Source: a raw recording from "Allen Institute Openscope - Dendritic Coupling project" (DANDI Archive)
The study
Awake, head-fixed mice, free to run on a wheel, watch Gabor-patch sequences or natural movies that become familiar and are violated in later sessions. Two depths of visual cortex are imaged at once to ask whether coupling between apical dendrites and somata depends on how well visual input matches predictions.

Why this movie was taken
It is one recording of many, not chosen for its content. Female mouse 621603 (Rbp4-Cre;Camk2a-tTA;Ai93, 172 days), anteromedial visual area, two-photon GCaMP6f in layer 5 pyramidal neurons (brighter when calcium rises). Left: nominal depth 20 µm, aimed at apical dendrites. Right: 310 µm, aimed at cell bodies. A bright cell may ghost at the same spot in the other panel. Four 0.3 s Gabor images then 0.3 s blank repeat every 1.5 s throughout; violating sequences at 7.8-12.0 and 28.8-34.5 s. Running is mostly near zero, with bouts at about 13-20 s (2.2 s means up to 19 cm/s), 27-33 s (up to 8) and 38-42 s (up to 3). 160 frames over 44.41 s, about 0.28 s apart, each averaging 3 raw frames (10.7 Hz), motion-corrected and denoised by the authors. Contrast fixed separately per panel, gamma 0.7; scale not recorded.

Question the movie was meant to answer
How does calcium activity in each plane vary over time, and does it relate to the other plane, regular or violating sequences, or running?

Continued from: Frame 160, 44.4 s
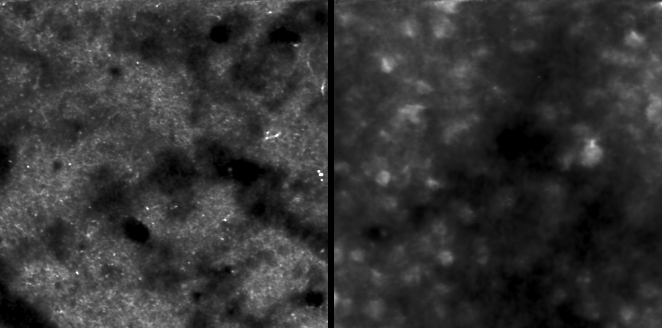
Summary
Layer 5 pyramidal neurons receive much of their feedback input on apical tufts and fire from deeper somata. Back-propagating and dendritic spikes can link the two compartments, and GCaMP6f reports the resulting calcium. Here a few somata at a time fired bursts lasting about a second, at rest (1.1, 5.3, 22.1 s), during running (14.0, 16.5 s) and during violation (8.9 s), while most neuropil stayed steady. The same somata often fired repeatedly, with the same tuft branches.

One group of tuft segments and a diffuse deep cluster fired together at 8.1, 17.3, 18.7, 22.1, 24.9, 32.7, 35.5 and 39.9 s. Several cells fired in a staggered relay at 30.7-31.6 s. Extensive tuft events came at 32.4-32.7 s and, at rest, 35.5-35.8 s, sharing most of their branches, with smaller ones at 37.1, 38.5, 40.2 and 42.2 s.

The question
Partly. Calcium in both planes comes in brief, sparse transients, and the planes are coupled: the active area in one follows the other (correlation 0.79, against 0.20 for the 95th percentile of time-shifted data). Three other Gabor recordings, one from the same mouse, give 0.37-0.79. Some soma-tuft pairs recur, notably the soma beside the dark zone with its hooked branch, six times, and the soma with the forked branch (5.3, 6.4, 14.0 s). No trunk is visible, so no pair is proven.

No clear effect of violation or running emerges. The second violation contained large surges, the first almost nothing, and the difference from regular sequences is within chance (p = 0.13 tuft, 0.29 somata, by time-shifting). Running was fastest at about 15.5-17.8 s, when activity was below average, and large tuft events also occur in a mouse that never ran. Tuft events show no preferred time within the sequence; somatic peaks cluster late in it here (p about 0.01), but not in the same mouse a day later.

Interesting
1. Tuft invasion may depend on burst size. The forked branch lit with its soma's three largest bursts but not with weaker ones at 3.4 and 24.6 s. In V1, about 40% of layer 5 somatic events, mostly small, fail to reach the tuft (PMC6974354). Burst size is not everything: another soma fired strongly at 37.1, 38.5 and 39.9 s, but its branches lit only the first two times. Confidence moderate. Test: unsaturated imaging of traced cells, relating somatic amplitude to tuft response.

2. Similar tuft branches and somata returned at 32.7 and 35.5 s: about 65% of the first event's tuft area was active again. This could be a recurring ensemble. I am fairly sure of the repetition, less of its meaning. Test: compare co-activation across the full session with time-shuffled data.

3. Tuft signals often peaked and ended before somatic ones (32.4-33.2 s). Slower somatic kinetics, known from other work (PMC6974354), may suffice, so dendritic spikes driving the bursts is only a guess. Confidence low. Test: sparse labelling with faster two-plane or voltage imaging, and local silencing of tuft inputs.

